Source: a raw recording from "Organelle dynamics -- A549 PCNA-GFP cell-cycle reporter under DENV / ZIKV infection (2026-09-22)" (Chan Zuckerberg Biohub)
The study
Live A549 human lung adenocarcinoma cells, endogenously tagged with PCNA-GFP, were left uninfected or infected with Dengue or Zika virus at MOI 5 and imaged in 3D on the mantis label-free and light-sheet microscope. Seeding was 70,000 cells per well. There are 28 fields per condition, one well each.

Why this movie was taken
It is one uninfected control field (well C2) in a systematic collection, not chosen for what it shows, so it may be uneventful. Left panel: PCNA-GFP fluorescence (white), a reporter of S-phase DNA replication foci. Right panel: label-free phase of the same field, one plane. 91 frames, 30 min apart, from 3 h to 48 h after the other wells were infected; 0.227 µm per pixel. The fluorescence is a projection that may not span the cells' whole depth, reduced in size, at gamma 0.55 and fixed contrast; the brightest parts can saturate. Bleaching, drift and focus are not corrected. No virus was added here, and no channel reports infection. Virtual-stain channels are not shown. Fields of one well can overlap, so they are not independent replicates.

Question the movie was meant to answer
How do the PCNA signal, cell-cycle behaviour and appearance of uninfected cells change, if at all, over about two days, as a reference for the infected wells?

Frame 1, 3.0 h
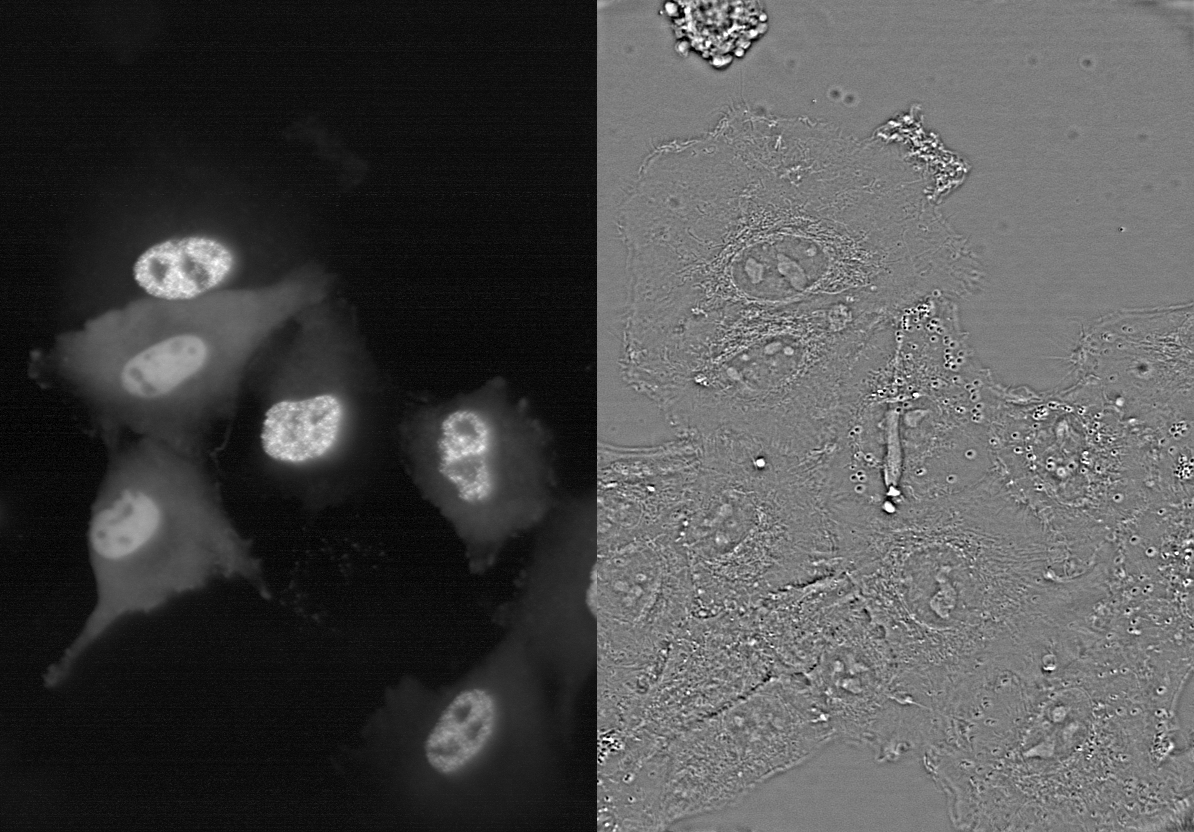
These A549 cells are spread, attached epithelial cells growing at a patchy monolayer's edge, next to bare substrate. PCNA is the ring-shaped clamp that encircles DNA and tethers polymerases. In S phase it loads at replication sites and forms foci; in G1 and G2 it is mostly diffuse in the nucleus, and when the nuclear envelope breaks down in mitosis it spreads through the cell. With no virus here, the field shows how unperturbed cells cycle, divide, move or die over two days, as a baseline for Dengue and Zika.

At 3 h the cells are unsynchronised. Four nuclei carry dense PCNA foci around dark nucleoli, so they are replicating DNA; the fine, widespread grain suggests early to mid S. One of these nuclei is constricted into two lobes. Two others, an upper one next to the edge cell and a lower one, hold smooth PCNA with appreciable cytoplasmic signal, placing them outside S, but G1 and G2 cannot be separated from one frame. Phase shows several more nuclei with clear nucleoli but little or no PCNA signal: these cells may be quiescent with low PCNA, or may lack the tag. Some cells contain many round droplets, probably lipid. No spread cell is rounding for mitosis. The rounded, blebbing body beyond the edge is a detached or poorly attached cell; one frame cannot tell whether it is dying or alive.

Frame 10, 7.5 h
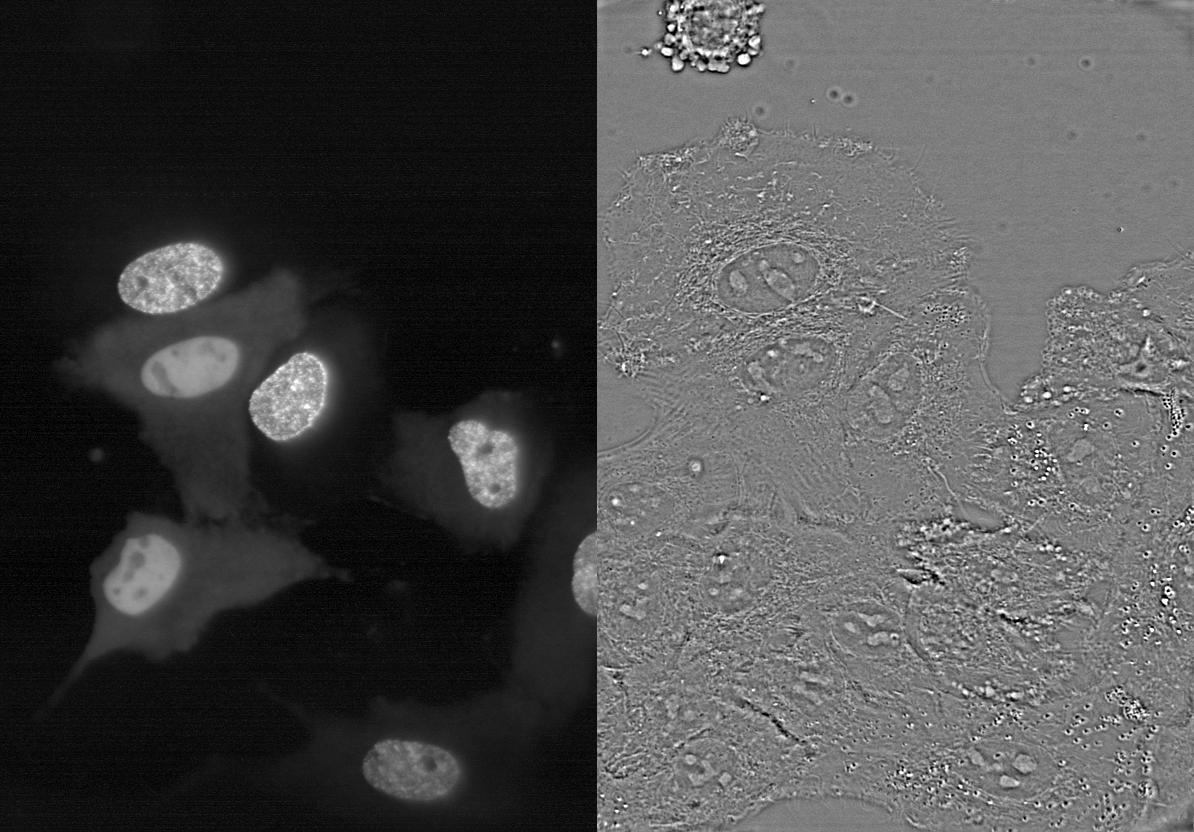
The tagged S-phase cells keep replicating, and one advances visibly: the central nucleus shifts from even PCNA grain at 3 h to foci lining the nuclear rim by 7.0 to 7.5 h. This is the classic mid-S pattern, when polymerases move to the peripheral and perinucleolar heterochromatin that fires after euchromatin. The edge-cell and lobed nuclei still carry foci. The lobed nucleus becomes more compact, so its constriction was probably mechanical deformation, not division. The lowest nucleus dims but stays granular; flattening, focus or bleaching could contribute.

The two smooth nuclei form no foci in 4.5 h and do not divide, which leans slightly toward G1, although both cells extend protrusions.

One cell divides: it pulls in its margins at 6.5 h, is a rounded doublet on retraction fibres at 7.0 h, consistent with cytokinesis, and a rough, re-spreading patch occupies its place at 7.5 h. Rounded up, it gives only a trace glow, a few percent of a tagged nucleus's signal or less, which could be weak tag expression or autofluorescence. So at least this PCNA-dark cell is cycling and probably lacks the tag or expresses it very weakly, rather than being quiescent.

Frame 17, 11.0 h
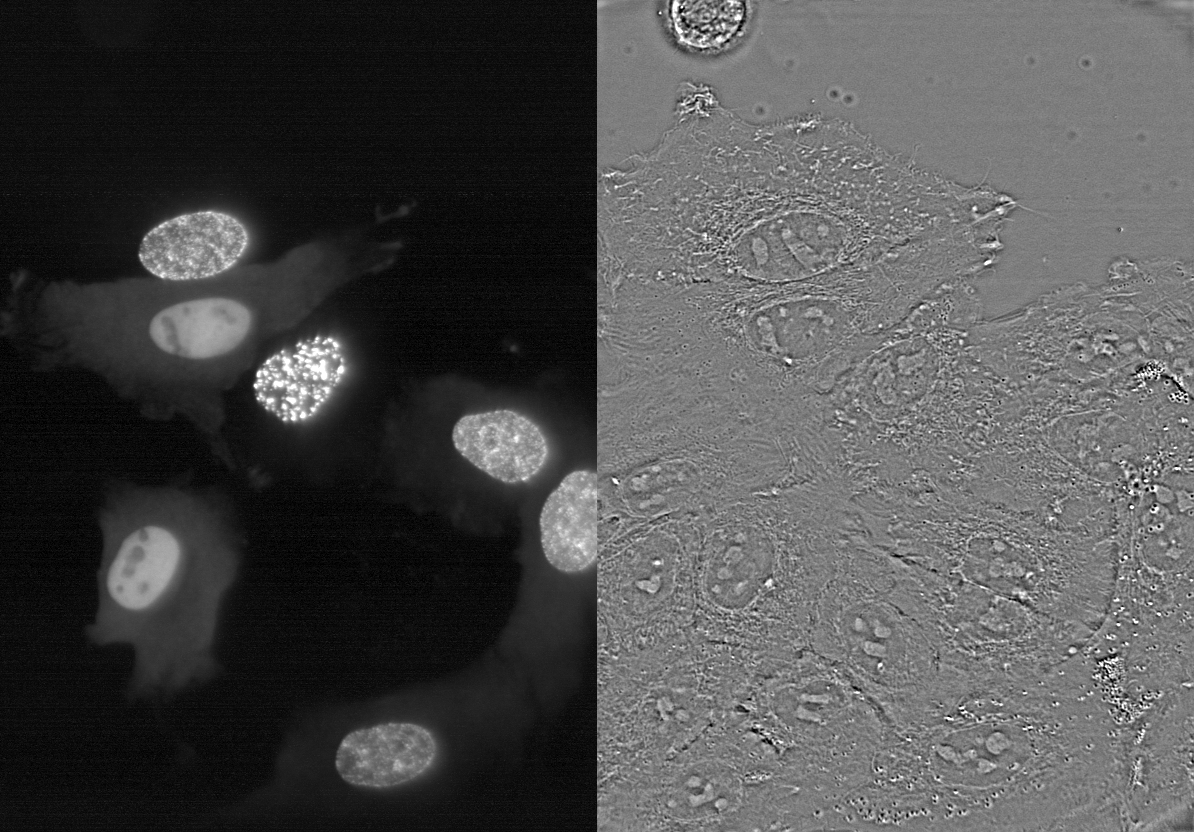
The central cell moves from mid into late S phase. Its PCNA leaves the fine grain and rim and gathers from 10.0 h into fewer, larger, brighter foci, while the nucleoplasm between them darkens by 11.0 h. Known from other work, this is when clustered forks copy the last compact heterochromatin. Some foci may saturate, so their brightness is not a measure of PCNA amount.

Three other S-phase nuclei (edge cell, formerly lobed, lowest) now show beaded rims, suggesting they are approaching or in mid S. A further granular nucleus enters view at the side. The lobed nucleus smooths into an oval, and the central one is briefly indented at 8.0 h, supporting reversible mechanical deformation. The two smooth nuclei still form no foci after 8 h, while their cells reshape and one retracts its tail.

Two adjacent PCNA-dark nuclei now lie where the rounded cell re-spread, supporting division. Neighbouring cells also spread into the gaps, filling the edge notch.

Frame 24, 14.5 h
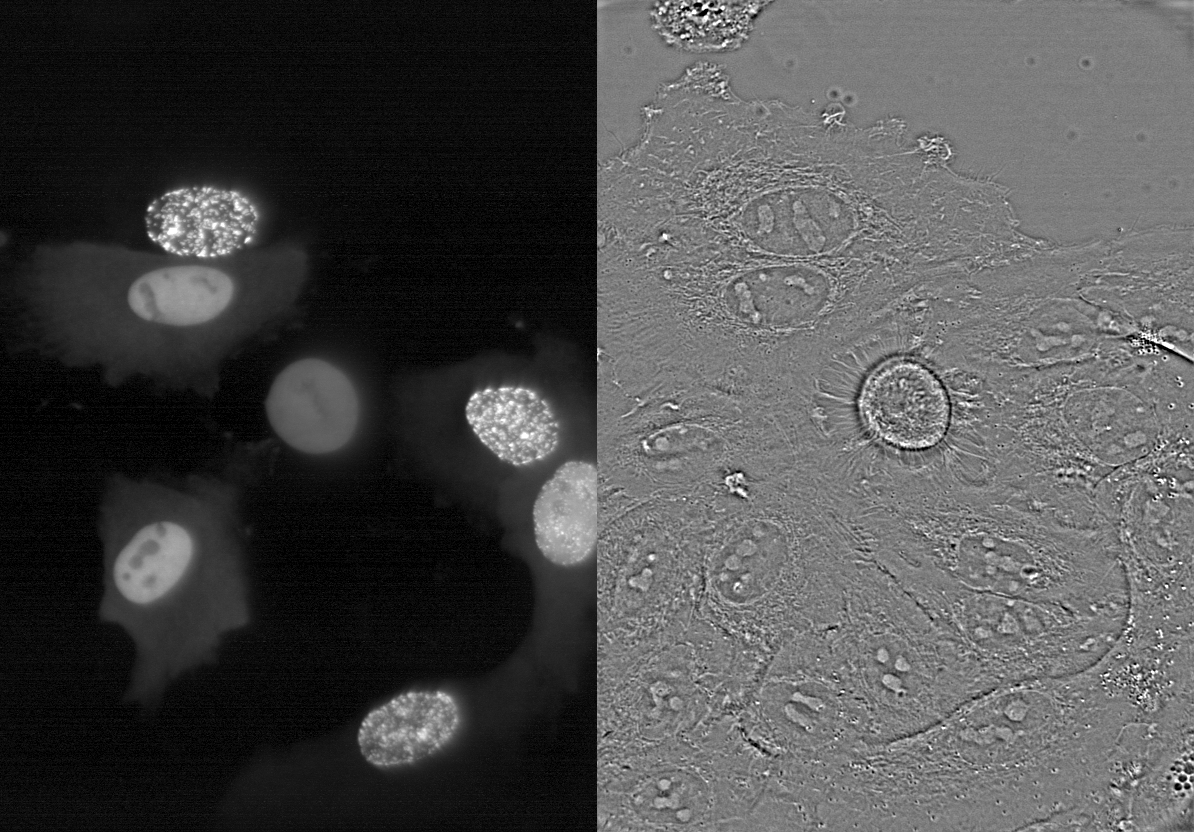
The central cell finishes replication and enters mitosis. Its late-S foci become fewer and larger by 11.5 h, then are gone by 12.0 h, leaving smooth nuclear PCNA around dark nucleoli: the clamps have been unloaded from DNA as the last forks finish, marking G2. By 14.5 h the cell has rounded up on retraction fibres, and its PCNA fills the whole cell evenly at lower intensity, as expected once the nuclear envelope breaks down and the protein dilutes into the cytoplasm. A faint dark band inside is probably condensed chromosomes excluding PCNA, perhaps a metaphase plate. G2 thus lasted roughly 2 to 3 h, after at least 8.5 h of S.

The two smooth nuclei have gone 11.5 h without foci or division, and are dimmer with more cytoplasmic PCNA than this G2 cell, so G1 or arrest now seems likelier for them.

The edge and formerly lobed nuclei coarsen their foci, moving through mid toward late S, with the lowest nucleus also progressing.

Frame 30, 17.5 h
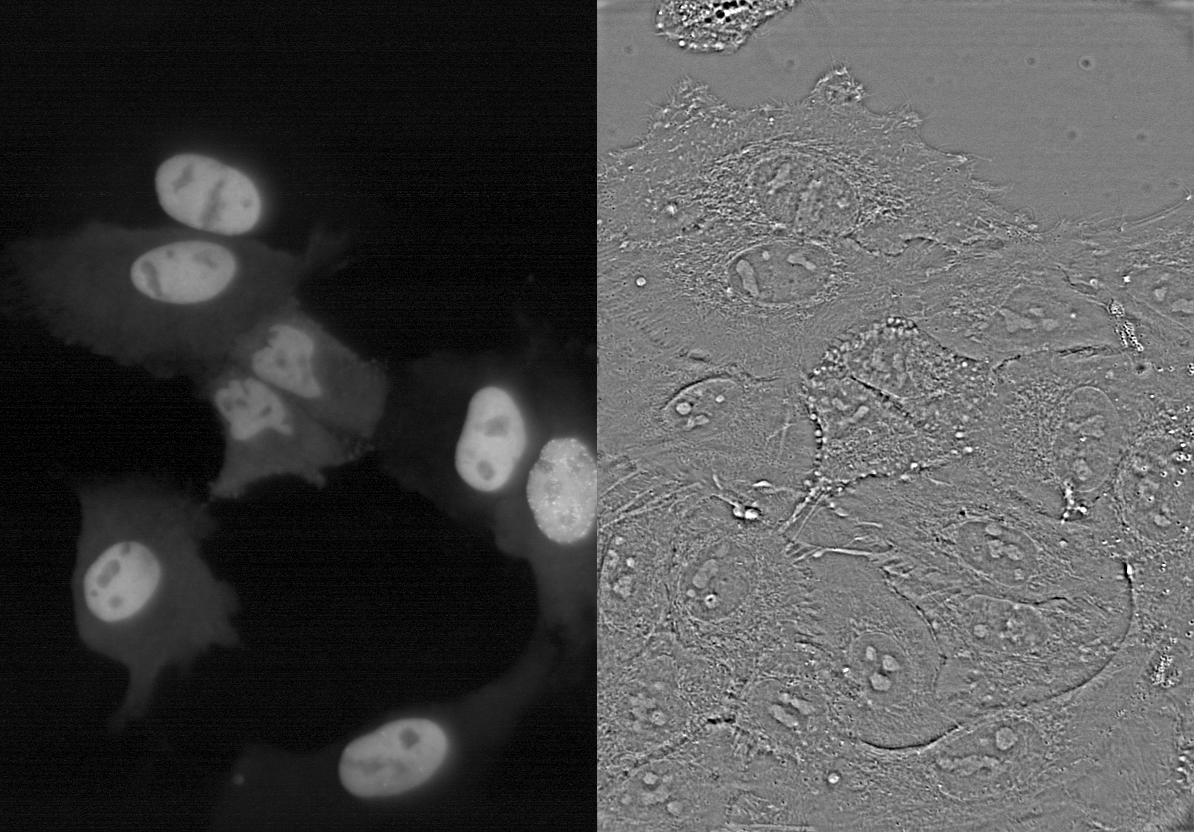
The central cell completes mitosis, while three neighbours finish S phase and enter G2. Two daughters separate by 15.0 h with PCNA throughout each cell, then flatten side by side by 15.5 h as PCNA begins concentrating in their nuclei. That marks nuclear envelope reassembly and renewed import, but the build-up is slow: at 17.5 h the nuclei are brighter yet still irregular, with considerable cytoplasmic PCNA and no foci, as expected in early G1. The two long-smooth nuclei share this combination of cytoplasmic signal and no foci, which further favours G1 or arrest for them.

The edge and formerly lobed nuclei pass from many coarse foci at 15.5 h to sparse bright ones at 16.0 h and nearly none at 16.5 h; the lowest follows by 17.0 h. As the last forks finish, clamps are unloaded and rejoin the diffuse nuclear pool. Foci were already present at 3 h, so S lasted at least about 13 h in these cells. The side nucleus keeps fine foci and is still replicating.

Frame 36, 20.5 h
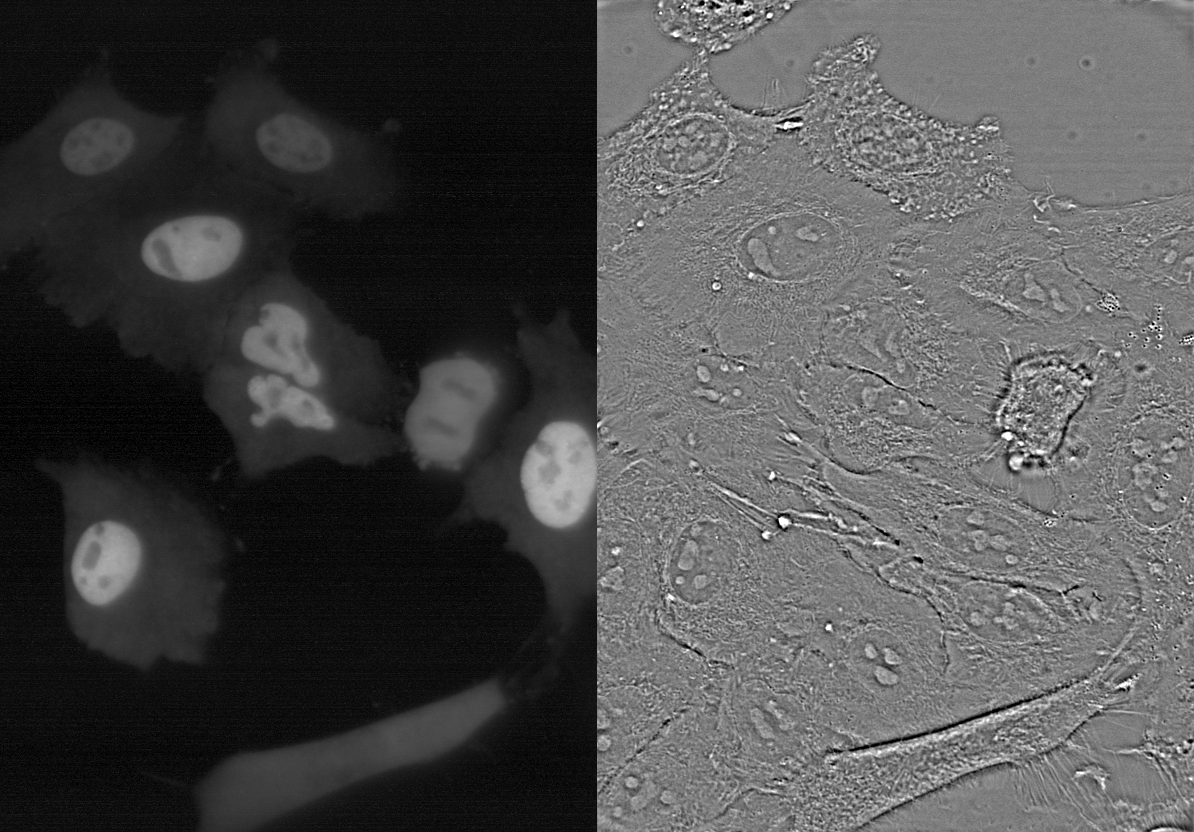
The three cells that recently entered G2 now enter mitosis in turn. In the edge cell, PCNA floods the cytoplasm as the nuclear envelope breaks down by 18.0 h. At 18.5 h it is a sphere on retraction fibres with a dark central band, probably PCNA-excluding metaphase chromosomes; two daughters follow at 19.0 h and respread. The formerly lobed cell loses its nuclear boundary by 20.0 h and reaches anaphase at 20.5 h, its two dark bars being separating chromosome sets. In the lowest cell, PCNA has escaped the nucleus although the cell is still elongated. G2 therefore took roughly 1.5 to 3.5 h.

The edge daughters regain smooth oval nuclei within about 1.5 h of division, whereas the central daughters remain deeply lobed after 5.5 h. That corrects my earlier reading of their shape as ordinary early G1: envelope reassembly or chromosome segregation may have been abnormal.

The side nucleus loses its last visible foci by 20.5 h, but differently from its neighbours: its foci fade and thin out gradually against a strong diffuse signal, without the large, bright late-S clusters the other cells passed through. It may have finished S, or replication may have tailed off incomplete. The two smooth nuclei still form none.

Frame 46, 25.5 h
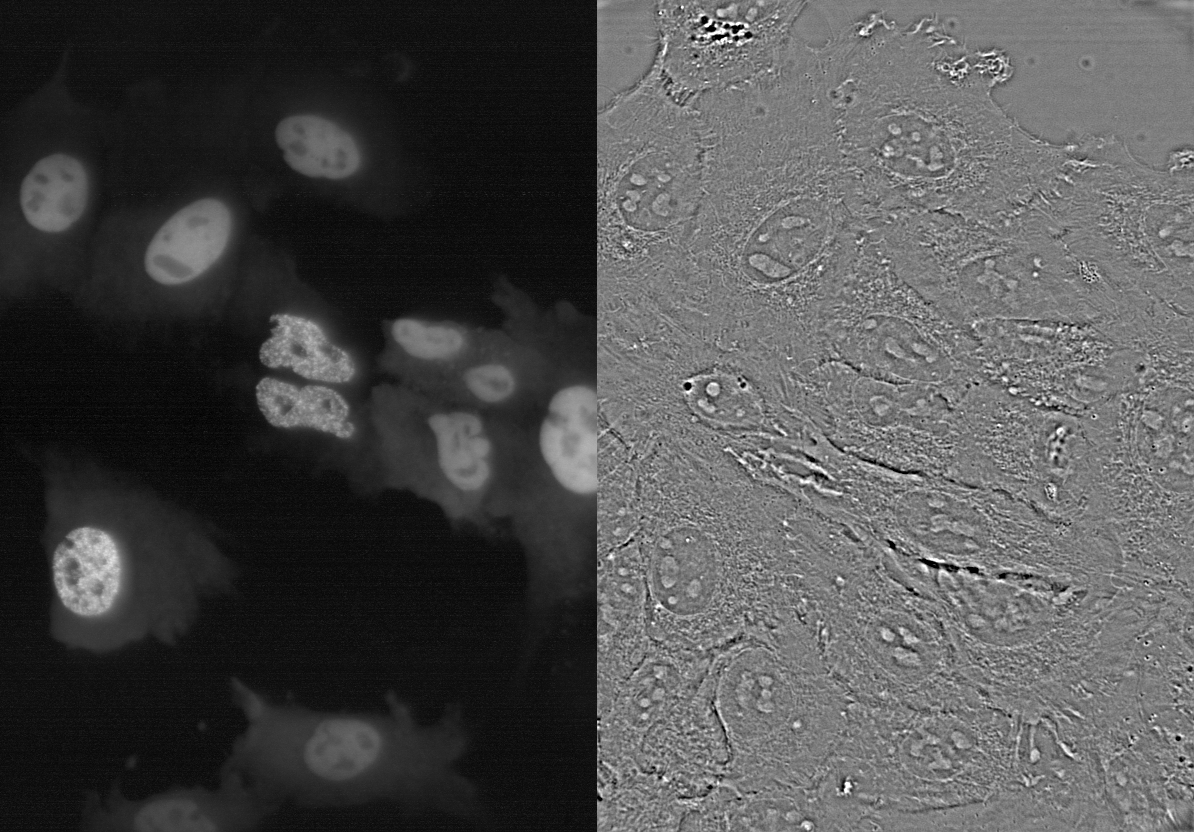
Three nuclei cross from G1 into S phase. The lower of the two lobed central nuclei forms PCNA foci by 21.0 h and its sister by 21.5 h, about 6 and 6.5 h after division, and their fine grain becomes denser by 25.5 h as more origins fire. Their abnormal shape has not blocked replication. The lower long-smooth nucleus also forms foci by 21.5 h, so its 18 h or more without them was a long G1, not permanent arrest as I had allowed; the upper one remains smooth.

The formerly lobed cell finishes division unevenly. One daughter has a lobed nucleus; the other has a main nucleus and a smaller body, narrowly linked at 23.0 h but separate by 24.0 h. Lagging chromosomes or faulty envelope reassembly could explain this. Both bodies concentrate PCNA, implying working import. Such defects therefore arise here without virus.

The lowest cell divides by 21.5 h, and its daughters rebuild oval nuclei. The edge daughters concentrate nuclear PCNA without foci, consistent with G1. The side nucleus remains focus-free for 5 h, either in a prolonged G2 or arrested.

The blebbing cell beyond the edge is alive: it flattens against its neighbours by 22.5 h and shows droplets and nucleoli. A PCNA-dark cell lines up chromosomes in metaphase at 25.0 h.

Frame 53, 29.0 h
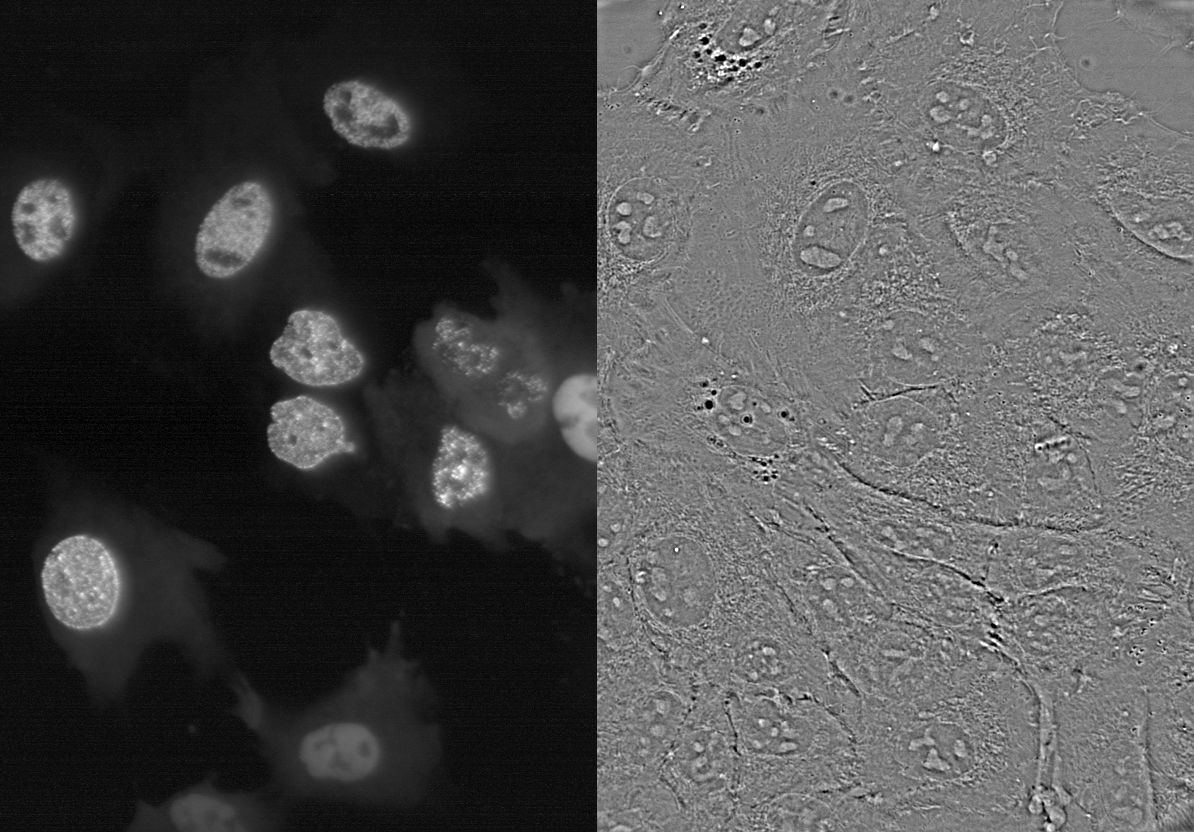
The PCNA-tagged cells cross from G1 into S phase almost as a wave. The upper long-smooth nucleus shows the first faint foci at 26.0 h, after at least 23 h without any, so it too was in a long G1 rather than arrested. The edge cell's daughters follow at 26.5 and 27.5 h, about 7.5 and 8.5 h after division, as clamps load at newly fired origins. Both progeny of the formerly lobed cell follow between 28.5 and 29.0 h, about 8.5 h after anaphase.

One of these is the daughter with two nuclear bodies. Both bodies lose most of their PCNA into the cytoplasm at 26.5 to 27.0 h, then partly regain it by 28.0 h. The cell stays spread and has only recently divided, so transient envelope rupture and repair is likelier than mitosis. Foci then form in both bodies together, probably because they share cytoplasmic S-phase kinases, although some could mark DNA repair.

The lower long-smooth cell now has finer, more even foci and a rim. The lowest cell's daughters and the side nucleus lack foci.

PCNA-dark cells are dividing briskly: one is in metaphase at 26.5 h, a neighbour in anaphase at 27.5 h and another in metaphase at 28.0 h, each with condensed chromosomes visible in phase.

